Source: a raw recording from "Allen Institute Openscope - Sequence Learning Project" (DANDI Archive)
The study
Head-fixed mice on a running wheel passively watch three 2 s natural movie clips (A, B, C) while two-photon microscopy images four visual cortical areas at two depths each. Random-order sessions come before and after training on the repeated sequence A-B-C. The study asks whether neurons come to predict a learned sequence, and whether this is common to several areas.

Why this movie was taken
It samples the random-order block (clips and grey screen) after 500 A-B-C repeats, 60 min into a training session; two earlier training sessions are on record. Awake male mouse, 145 days, Cux2-CreERT2;Camk2a-tTA;Ai93: GCaMP6f in upper-layer excitatory neurons, brighter when a cell fires. Lateromedial area (LM), 259 µm deep. Left: fluorescence; right: dF/F against each pixel's clip median, 0 to +62%; speckle is noise. 142 frames, 0-59.32 s, about 0.42 s apart, each averaging 4 raw frames; 1.21 µm/pixel; smoothed, motion-corrected by the authors. Onsets every 2 s from -1.2 s: A B C A A B B C grey A C A B grey A C B grey C grey A B B C C B C grey B A A. Running: 33 cm/s in the first 3 s, falling to about 0 from 6 to 48 s, then rising to 26.

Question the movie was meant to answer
Which cells change brightness, when, and is there any relation to clip, grey screen or running?

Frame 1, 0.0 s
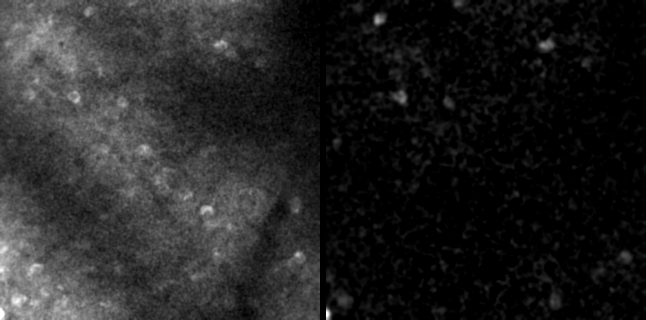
These are excitatory neurons in the upper layers of LM, a higher visual area that receives much of its input from primary visual cortex. When such a neuron fires, calcium enters through voltage-gated channels and binds GCaMP6f, which brightens within tens to hundreds of milliseconds and fades over several hundred more, so each averaged frame reports recent spiking rather than single spikes. The sensor fills the cytoplasm but is largely kept out of the nucleus, so several somata appear as rings within a diffuse glow of dendrites and axons; the broad dark bands are probably shadows of overlying blood vessels.

The experiment asks whether these cells follow the current clip, the learned A-B-C order, or the animal's state. Running matters because in mouse visual cortex locomotion and arousal often raise excitatory responses.

Now the mouse is running fast, 1.2 s into clip A, and activity is sparse. A handful of scattered somata stand above their own medians, including a neighbouring pair in the upper left of the field and, most strongly, a cell cut off at the lower left corner. The bright ring right of centre shows almost no dF/F, so its brightness is baseline, perhaps high expression or resting calcium. One frame cannot separate clip A from running.

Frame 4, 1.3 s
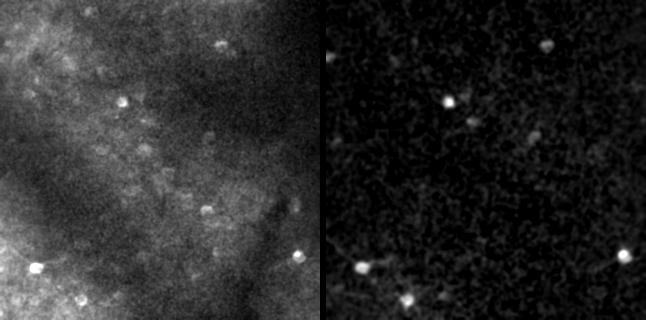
Different neurons have taken over the firing as clip A gives way to B. The right-hand member of the upper-left pair is already raised about 20% at 0.4 s, late in A, then saturates at 0.8 s, as B begins, and is dimming at 1.3 s, as expected when a short burst ends and calcium is cleared. Its first spikes therefore came before B. Its left-hand partner fades over the same period, so these neighbours are not driven together. An upper-right neuron active late in A also peaks at 0.8 s and fades. Three other somata then brighten sharply at 1.3 s, two at the lower left and one at the lower right. The upper of the lower-left pair also lights thin processes, probably dendrites filling with calcium as spikes propagate back into them. The corner cell active at the start is now quiet.

The mouse runs fast throughout, so steady running alone cannot explain this turnover. The staggered onsets could reflect different features of B, the end of A, or spontaneous bursts. A-B is also the trained order, but one unrepeated transition cannot reveal prediction.

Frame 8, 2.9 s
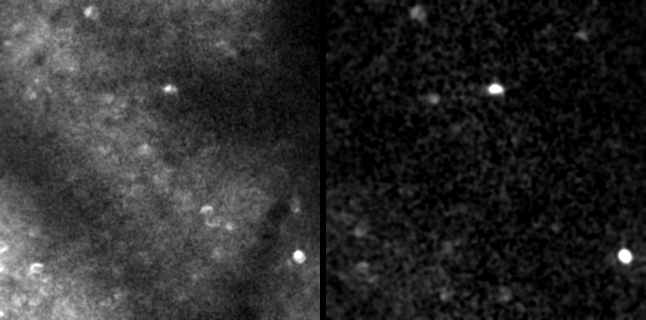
The population keeps passing activity among a few neurons during clip B, but one cell holds on. The lower-right neuron stays strongly bright from 1.3 to 2.9 s, dipping slightly near 2.1 s before recovering. GCaMP6f should fade well within that time after a single burst, so this cell probably fires repeatedly. The two lower-left neurons and the upper-left one instead return close to baseline by 2.1 s, the upper of the lower-left pair fading first.

At 2.5 s three more cells are firing: one about two cell widths left of that upper-left neuron, which is already fading at 2.9 s, one in the upper middle, which brightens further, and one near the top edge, faintly raised from 2.1 s and lighting a short process at 2.5 s. All start before C begins at 2.8 s, so C cannot have triggered them. Late content of B, spontaneous firing or expectation of C all remain possible. Running is still fast, so it could support the sustained cell but does not explain the staggered timing.

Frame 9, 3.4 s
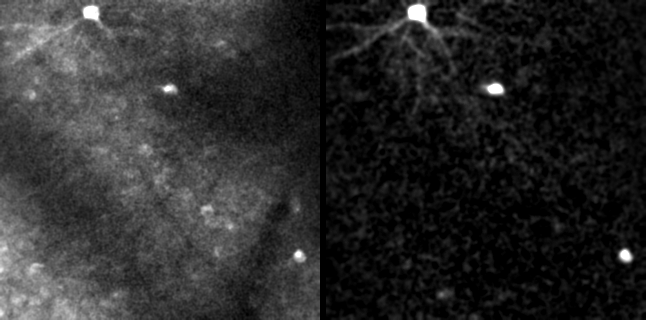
One upper-layer neuron near the top edge now fires by far the strongest burst so far. Its soma was already active at 2.5 s, before C began, and had eased by 2.9 s; by 3.4 s, 0.6 s into C, it saturates the display and lights branches reaching on the order of 100 µm. The fan of processes, lying largely within the imaging plane, is probably its basal dendrites: a dense burst sends spikes back into them and opens calcium channels along the branches, possibly helped by local dendritic spikes. One averaged frame cannot show the order of soma and dendrite.

The upper-middle neuron stays bright from before C into it, and the lower-right neuron also remains active, perhaps slightly weaker. The briefly active neuron left of the upper-middle one has returned to baseline.

The jump to a branching burst could be a response to C's opening, but the cell had begun to fire before C, so C may only have strengthened activity already under way. The mouse is also starting to slow, and this A-B-C run occurred by chance. Later C onsets, without running, will be the useful test.

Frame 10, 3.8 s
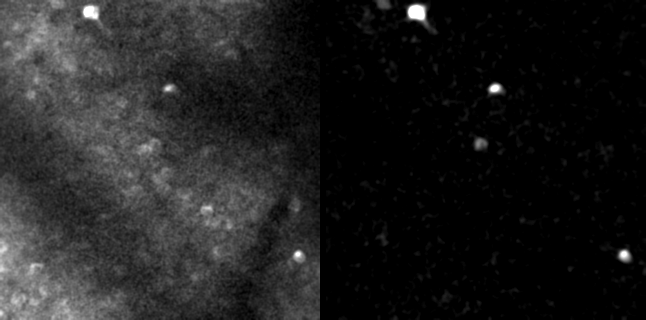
The large burst near the top edge is receding from the dendrites, while the soma stays loaded with calcium. By 3.8 s the long branches have sunk into the noise and only a short stub next to the still-saturated soma remains. Thin branches have much membrane for their volume, so pumps and exchangers clear their calcium faster than the soma's; fewer spikes or the end of local dendritic events would speed the loss. The dF/F background has dropped across the field too, so a small depth shift as the mouse slows could also have taken the thin branches out of focus.

The upper-middle and lower-right neurons are dimmer but still active, so neither is tied to one clip. A second of C has now passed, and a new neuron below the upper-middle one lights weakly as a ring, the cytoplasmic pattern expected of GCaMP6f. Another soma just left of the bursting cell is faintly raised. C's changing content could recruit them, but so could spontaneous firing.

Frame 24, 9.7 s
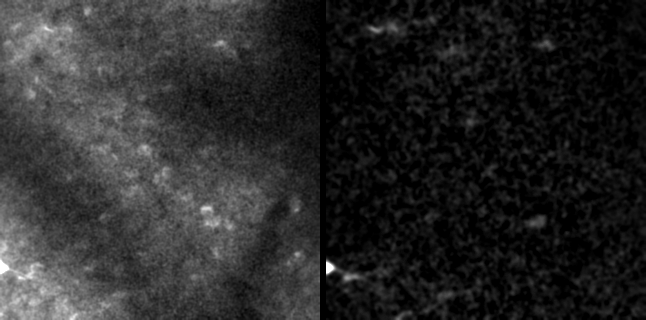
As the mouse comes to rest, LM keeps the same sparse pattern, but with a new cast. The top-edge burster, still loaded at 4.6 s, is close to baseline by 5.9 s, and the long-active lower-right and upper-middle neurons also fall away. Their silence coincides with both slowing and the end of C at 4.8 s, so lost locomotor drive and lost visual drive are not separable.

The upper-right neuron is the first hint of clip locking: it is bright at 5.0-5.9 s in one A clip, dims at 6.7 s, and recovers more weakly at 7.2-7.6 s in the next. It was also active late in the opening A, during running, so it has fired in three of three As. The phase differs, however, from within 0.7 s of onset to more than a second later, so chance or one long spontaneous episode remains possible. A bottom-edge neuron fires mainly in the first of these As, and a central one only in the second.

By 9.7 s, 0.9 s into B, a neuron cut by the left edge bursts strongly at rest, filling a probable dendrite. Running is therefore not required for large events. The faint field-wide rise could be neuropil activity or stray light from the screen.

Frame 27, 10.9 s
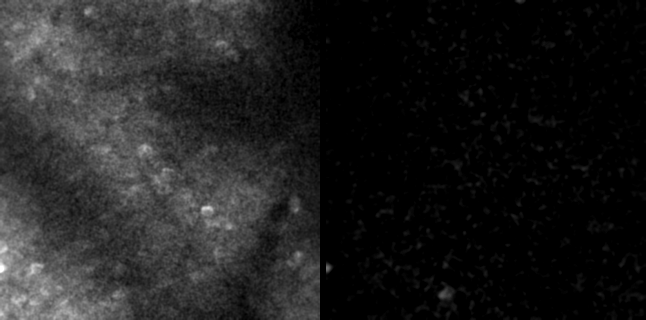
LM quiets as the first of two consecutive B clips ends, and the left-edge burst winds down. This neuron's probable dendrite is lost by 10.1 s while its soma still saturates; the soma then shrinks and dims to a weak remnant by 10.9 s. The top-edge burster faded in the same order, fitting faster calcium clearance from thin processes, although slight refocusing could hide a branch.

The bottom-edge neuron that fired around the A clips fires again at 10.5 s, 1.7 s into B, and is fading by 10.9 s. Its return under a different clip argues against strict A tuning. It began before the second B at 10.8 s, so that onset did not trigger it. The weaker upper-left and upper-right signals also disappear.

The diffuse background falls as B ends, with the mouse at rest throughout. Less neuropil activity or less stray light from the screen could cause this, so it is not clear evidence of a network change. The second B is only about 0.1 s old, too early to judge whether it recruits the same cells.

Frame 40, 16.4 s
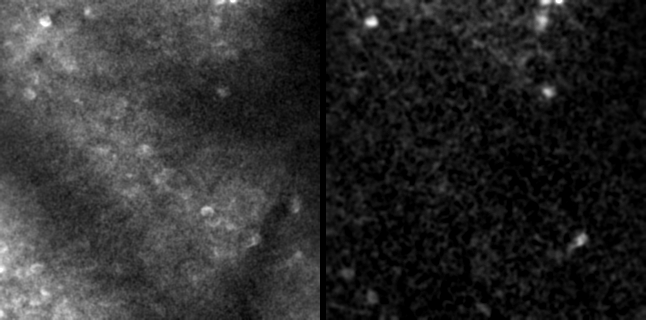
The first repeat tests give mixed answers. The left-edge neuron, weak at 10.9 s, saturates again by 11.4 s, 0.6 s into the second B, having burst 0.9 s into the first. That suggests tuning to B's content, but two trials could be chance, and it fires again in C at 13.0-13.5 s, with a slanted process, probably its dendrite, lit at 14.7 s.

C at 12.8 s also recruits the top-edge burster, now at rest: it rises at 13.9 s, saturates at 14.3 s, 1.5 s into C, and fades by 15.1 s. Only a short process lights this time. A link to C survives, but firing comes later than in the first C and running is not needed for it. Two weaker upper-middle neurons are active at 13.5 s, and probably a close neighbour of the lower one at 14.7 s.

At 15.6 s, 0.8 s into grey, LM is nearly silent. By 16.4 s several scattered neurons fire, including cells at the top edge, upper left and lower right, while the diffuse signal rises in proportion to baseline brightness, as neuropil calcium would under a constant screen. Neither a clip nor running is therefore required. Internally generated activity is the likeliest source; a late response to the grey screen remains possible.

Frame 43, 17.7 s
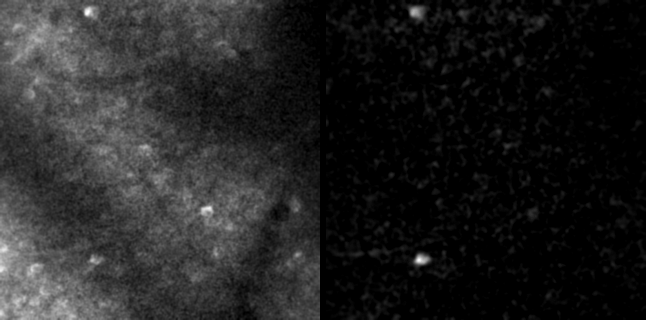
LM hands its activity from the neurons that fired spontaneously in the grey period to two others as clip A begins at 16.8 s. The grey-period cells wind down: the upper-left and lower-right neurons are already weak at 16.8 s, too close to A's onset for A to have silenced them. The top-edge and upper-right neurons last slightly longer and are nearly gone by 17.7 s. These staggered declines look like separate bursts ending while calcium is cleared.

The top-edge neuron that fired in the first two C clips, left of the grey-period group, rises at 17.2 s, 0.4 s into A, and is still bright at 17.7 s. Firing in A argues against strict C tuning. A lower-left neuron, barely raised at 17.2 s, then flares at 17.7 s with a faint thin process, probably a dendrite. Both timings suit responses to A's content, with the mouse at rest, but chance bursts remain possible.

Diffuse background falls too, as the grey-period neuropil activity subsides, though a change in stray light as the clip replaces grey could contribute.

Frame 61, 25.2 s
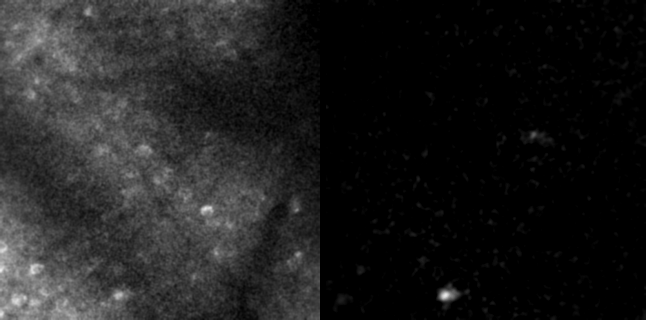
Neurons in LM keep relaying activity at rest, and two cells now offer possible clip relations. The top-edge burster, still raised from A, saturates at 19.4 s, 0.6 s into C, so it has fired strongly in three of three Cs; but it also fires weakly into the next A and B, against strict C tuning. A left-edge neuron in the upper field peaks at 18.5 s, is faint at 20.2 and 21.5 s, and is bright again at 22.7 s, late in two A clips. Late content could drive it, but two trials could be chance.

The bright ring right of centre, quiet 0.9 s into the first A, bursts at 18.1 s, 1.3 s into it, and again at 21.5 s, 0.7 s into the second A, lighting radiating dendrites both times. Its high baseline therefore did not mean an unresponsive cell, and its phase within A is not fixed. By 22.3 s its dendrites have cleared while the soma remains loaded.

At lower left, a close neighbour of the 17.7 s cell bursts by 20.2 s. The bottom-edge neuron fires again from 23.6 s and the lower-right neuron of the opening run at 24.0 s, beside another cell right of centre. The bottom one persists at 25.2 s but began before the 24.8 s stimulus change.

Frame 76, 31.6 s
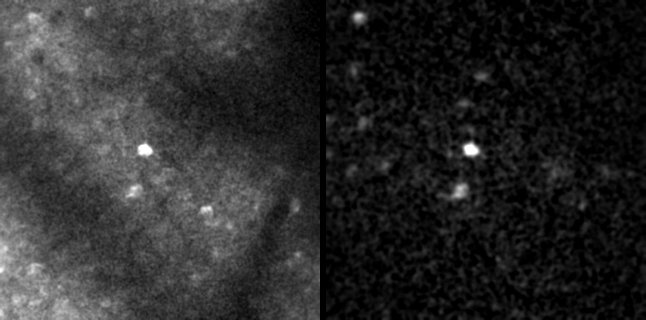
LM keeps relaying short bursts at rest, and one central neuron now fires twice under different clips. This soma brightens at 29.4 s, 0.6 s into C, peaks at 29.9 s, dims by 30.3 s, then saturates at 31.6 s, 0.8 s into B. The dip implies renewed spiking rather than slow calcium clearance, and argues against tuning to one clip. A neighbour just below it fires only with the second burst, so shared input is possible.

During grey, the bottom neuron fades while a lower-left cell fires at 26.1 s amid a local diffuse rise, probably neuropil or refocusing. Two upper-left somata and several near the bottom fire late in A, at 28.2-28.6 s, then largely fade.

The earlier hints weaken. No strong left-edge burst appears at 31.6 s in B, nor did one in the previous B. The possible late-A neuron is silent at 28.6 s; the left-edge cell that fires in C lies elsewhere and is a different neuron. The top-edge burster, active in the first three Cs, stays at baseline through this one.

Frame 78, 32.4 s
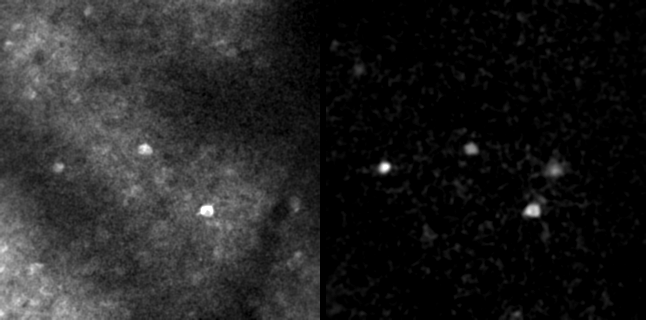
The bright-ring neuron right of centre fires again. It sits near baseline at 31.6 and 32.0 s, then rises sharply by 32.4 s, about 1.6 s into B. Its earlier bursts came 1.3 and 0.7 s into two A clips, so tuning to one clip is unlikely, although features shared by both clips could drive it. The dF/F still shows a slightly dimmer centre, fitting GCaMP6f kept out of the nucleus.

Activity turns over one cell at a time. The central neuron dims steadily, as expected when a burst ends and calcium is cleared. Its weaker neighbour below is gone by 32.4 s, and the upper-left corner cell fades faster still. A left-hand neuron appears by 32.0 s and stays bright. A diffuse glow to the right peaks at 32.0 s, probably a cell just out of focus.

With the mouse at rest and B not yet over, neither running nor a clip change triggers these onsets. B's content or spontaneous firing could.

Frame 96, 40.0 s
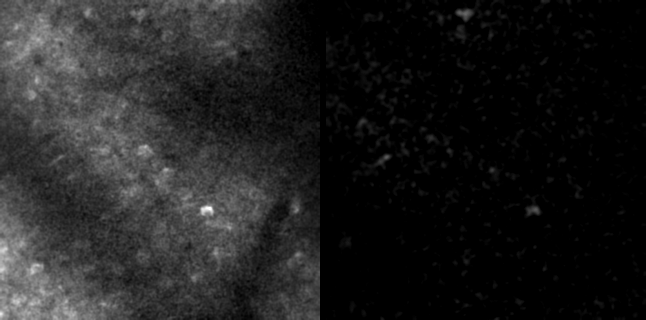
The bright-ring neuron right of centre keeps firing after its visual drive ends. It saturates at 32.8 s, as B gives way to grey, and stays saturated to 35.3 s, into C. Its dendrites show that this is not one slow decay: they light at 32.8 s, are dark at 33.2 and 33.7 s while the soma stays loaded, and light again at 34.1-34.5 s, 1.3 s or more into grey. A second dense burst therefore occurred without a clip. Known possibilities include recurrent input or a stimulus-off response; this trial cannot separate them. The soma dims during C and is near baseline by 37.4 s, with a weak revival in A at 39.5-40.0 s.

The other neurons active at 32.4 s fall silent by 33.7 s. An upper left-edge neuron, well apart from the late-A candidate and so a different cell, starts by 35.8-36.2 s in C and peaks in grey at 37.4 s. Both the late-A candidate and the top-edge burster stay quiet. Brief, weaker activity passes through scattered cells at right and lower left. At 40.0 s a thin, probable dendrite lights at left without a visible soma, perhaps from an out-of-plane cell. The mouse remains at rest throughout.

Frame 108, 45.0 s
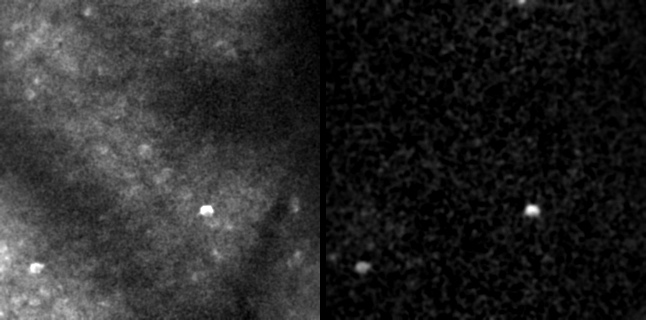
LM somata fall nearly silent through two B clips, then a few neurons fire together just before C. A lower-left neuron bursts at 40.8 s but has faded by 41.7 s, fitting a short burst followed by rapid calcium clearance. Because B starts only at 40.8 s, late A or spontaneous activity is the likelier source. Weaker signals at upper left and upper right then pass, and almost no soma is active from 42.5 to 44.2 s.

At 44.6 s, 1.8 s into the second B, the bright-ring neuron saturates again, with at most a faint dendrite, and a lower-left neuron just right of the 40.8 s burster saturates with a thin process. Both precede C at 44.8 s, so C did not start them; B's late content, expectation after B or spontaneous firing remain possible. At 45.0 s the ring stays bright, the lower-left cell is already dimming, and a top-edge cell joins.

The bright-ring neuron was quiet late in the first B (42.5 s), weakening a link to late B. Nor does the left-edge neuron burst 0.9 s into that B, further weakening its B hint. The mouse remains at rest.

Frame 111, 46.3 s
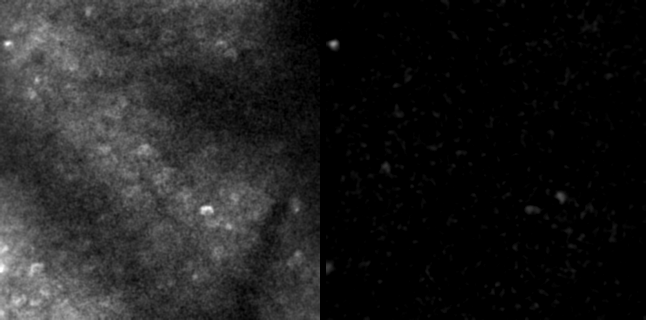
LM relays its activity again within a single C clip, so the group that was active together around 45.0 s does not stay together. The top-edge neuron is gone by 45.4 s and the lower-left one fades over the next frames. The bright-ring neuron is still strong at 45.4 s, then dims to a weak signal at 46.3 s, as expected if spiking stopped near 45.4 s and calcium was then cleared. Its baseline ring remains.

A left-hand neuron fires at 45.4 and 45.9 s and is nearly gone by 46.3 s. An upper left-edge neuron, the one that started late in the previous C, appears at 45.9 s and brightens to 46.3 s, 1.5 s into C. Its two onsets fall at the same phase, just over a second into C, so C's later content is a candidate, though its stronger grey-period peak argues against strict tuning. The top-edge burster of the first three Cs is quiet.

A weak neighbour of the bright-ring cell appears last. Diffuse background falls, through less neuropil activity or less stray light from the screen.

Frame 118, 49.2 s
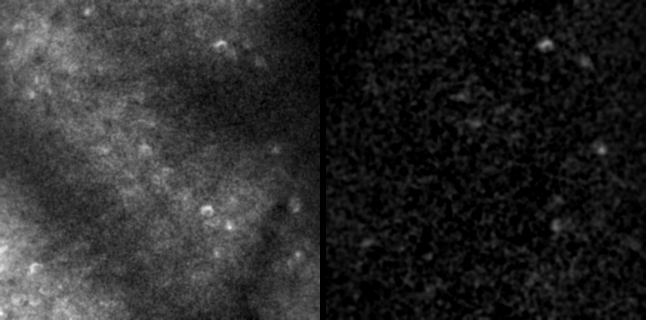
LM recruits a broader group of neurons late in the second C clip, just as the mouse's rest ends. The weak neighbour of the bright-ring cell flares at 47.1 s, 0.3 s into this C, but its signal had begun in the first C, so the new onset did not start it. By 48.0 s it is gone, and the bright-ring, upper-right and right-hand neurons are active. By 48.4 s the bright-ring cell has faded, while about eight others are bright, including the upper-right neuron of the early A clips with a neighbour, a central-left pair and several at the lower right. All of this precedes B at 48.8 s.

C's late content is one explanation, but the first C showed no such group. Rising arousal is another: in mouse cortex, it often increases just before running. It is not required, because about as many somata were active mid-rest at 16.8 and 31.6 s.

The upper left-edge neuron is only faint at 48.0 s and undetectable at 48.4 s, weakening its late-C link. The bright-ring cell fires later than in the first C, so its timing is not fixed. Upper-right and right-hand signals return at 49.2 s alongside a field-wide rise as B begins, through neuropil activity or stray light from the screen.

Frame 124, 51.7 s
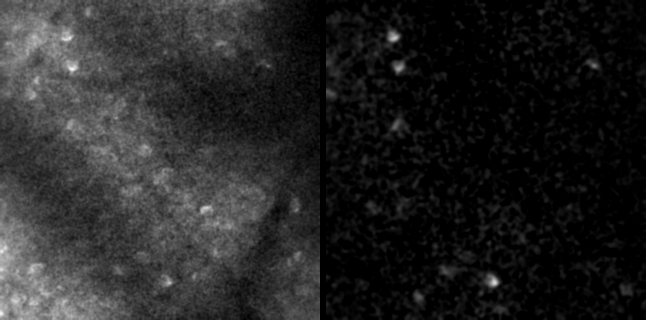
LM somata go almost silent through B as the mouse begins to run again, then three neurons fire together early in C. The upper-right and right-hand cells fade by 50.1 s, leaving only faint somata at upper left and lower right, so running onset alone does not broadly raise spiking here. The diffuse signal does the opposite and is high at 50.1 s, before easing. Part may be neuropil activity, but stray screen light during B could add to it.

By 51.3 s, 0.5 s into C, two upper-left neurons and one near the bottom are suddenly bright, having been at or near baseline at 50.9 s. All three are already dimmer at 51.7 s, as expected when short bursts end and calcium is cleared. A weaker upper-left soma and an upper-right one follow. This abrupt, shared timing suits a response to C's opening, but the trio did not appear as a group at the same phase of the previous two C clips. Movement or arousal may gate it, or the coincidence may be chance.

C now coincides with running again, yet the top-edge burster stays quiet, as in the previous four Cs. C plus running is therefore not sufficient, although the running speeds may differ.

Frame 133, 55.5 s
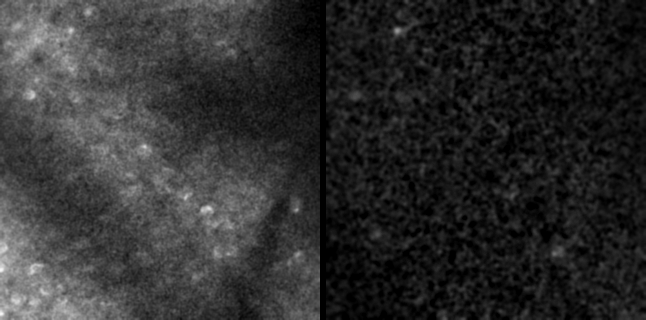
LM falls back to sparse, single-cell firing as C ends and grey begins, although the mouse is speeding up. The trio from C's opening fades by 52.2 s. Late in C, a neuron in the upper-left corner briefly lights with thin processes, as does a long fibre at lower left without a visible soma, probably a dendrite whose cell lies out of plane. Running could also have shifted it into focus.

At 53.0 s, just into grey, only a left-edge soma stands out. By 53.4 s, 0.6 s into grey, an upper-left neuron bursts strongly and is still bright at 53.9 s, then decays over about 0.8 s as calcium is cleared. It is probably the weaker cell active in C, and was at baseline between the two events, so it fires again without a clip, arguing against strict C tuning.

By 55.5 s, 0.7 s into B, only one upper-left soma with a short process and a few faint cells are raised. No left-edge burst accompanies this B, further weakening that hint, and few somata respond to running. The diffuse signal, however, is the highest so far, about 5% above its median. Neuropil driven by running or B could contribute, but so could stray screen light, because the field has brightened after every B onset.

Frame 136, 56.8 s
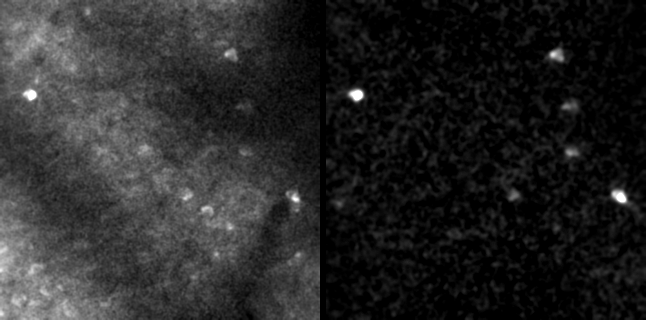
LM shifts from near-silence to a staggered recruitment of separate neurons late in clip B, while the mouse is running. A left-edge soma in the upper field, the same cell that fired late in two A clips, is barely raised at 55.5 s, climbs to saturation by 56.4 s and stays loaded at 56.8 s. That stepwise rise suggests spikes accumulating calcium over several hundred milliseconds, and its start in B argues against strict late-A tuning. A right-edge neuron follows more slowly, then saturates at 56.8 s, while an upper-right cell builds from 56.4 s. The soma just left of the bright-ring cell is already fading from 56.4 s, and the lower-right cell is gone by then.

Most of these onsets precede A at 56.8 s, so A did not start them. Two weaker right-hand somata appear only at 56.8 s, when late B or A's very first moments are both possible.

Diffuse signal peaks at 55.5-56.0 s, as the first soma rises, then falls while the others brighten. It is therefore a poor guide to somatic firing, and part of it may be stray screen light during B. Running or arousal may help, but this selective pattern suggests distinct inputs to each cell. The bright-ring neuron stays at baseline.

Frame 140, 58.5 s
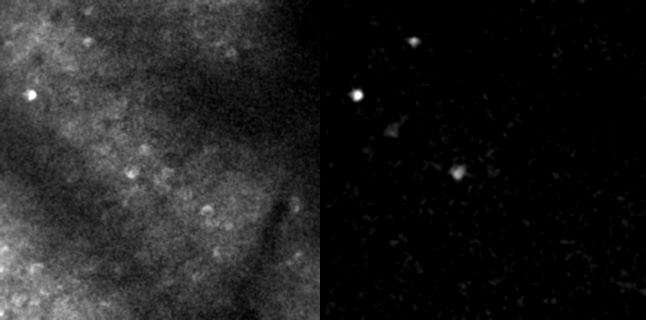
LM passes activity from its right-hand cells to a few on the left and centre during clip A, with the mouse running. The right-edge and upper-right neurons fade from the start of A and are essentially gone by 58.5 s, as expected when bursts begun late in B end and calcium is cleared. One right-hand soma dims, brightens again at 57.6 s and then fades, so it probably fired a second time.

The left-edge neuron also dims until 57.6 s, but is saturated again by 58.1 s and stays bright. Calcium clearance alone cannot produce that rebound, so it must have resumed spiking, about 1.3 s into A. This is the earlier late-A candidate, and the phase matches its 18.1 s rise, so the link is revived; but it missed other A clips and had just burst late in B, which argues against strict tuning.

At 58.5 s an upper-left and a central soma fire, with a weaker cell and short process at left. They precede the next A at 58.8 s. The background falls while running continues, so it does not simply follow running; the change of clip, through neuropil or stray light, is a likelier influence.

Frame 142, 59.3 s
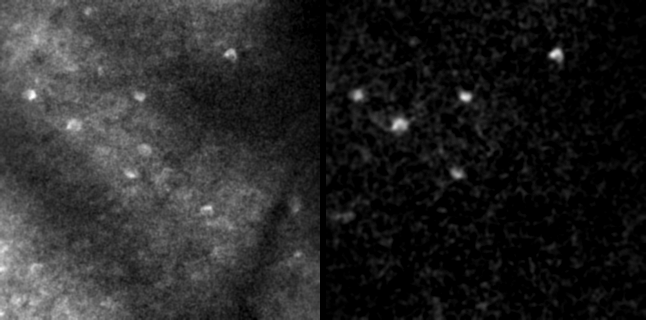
LM ends the movie as it began, with a few neurons firing in turn while the mouse runs. The central soma, already active late in the first A, saturates at 58.9 s and dims by 59.3 s, as expected when a burst that predates the second A ends and calcium is cleared. The upper-left cell fades. The left-edge neuron weakens but stays loaded, perhaps through some continued spiking.

An upper-right neuron rises at 58.9 s, probably too soon after A's onset at 58.8 s for A to have started it, and strengthens by 59.3 s. Two more somata, at left and upper middle, appear about 0.5 s into A. A's opening could drive them, but the left one lies where a weak signal faded earlier, so it may be refiring.

Over the whole minute, no cell seen here is reliably tied to a clip, to grey or to running. Sparse, variable firing dominates, and with so few trials clip tuning or prediction is not excluded.

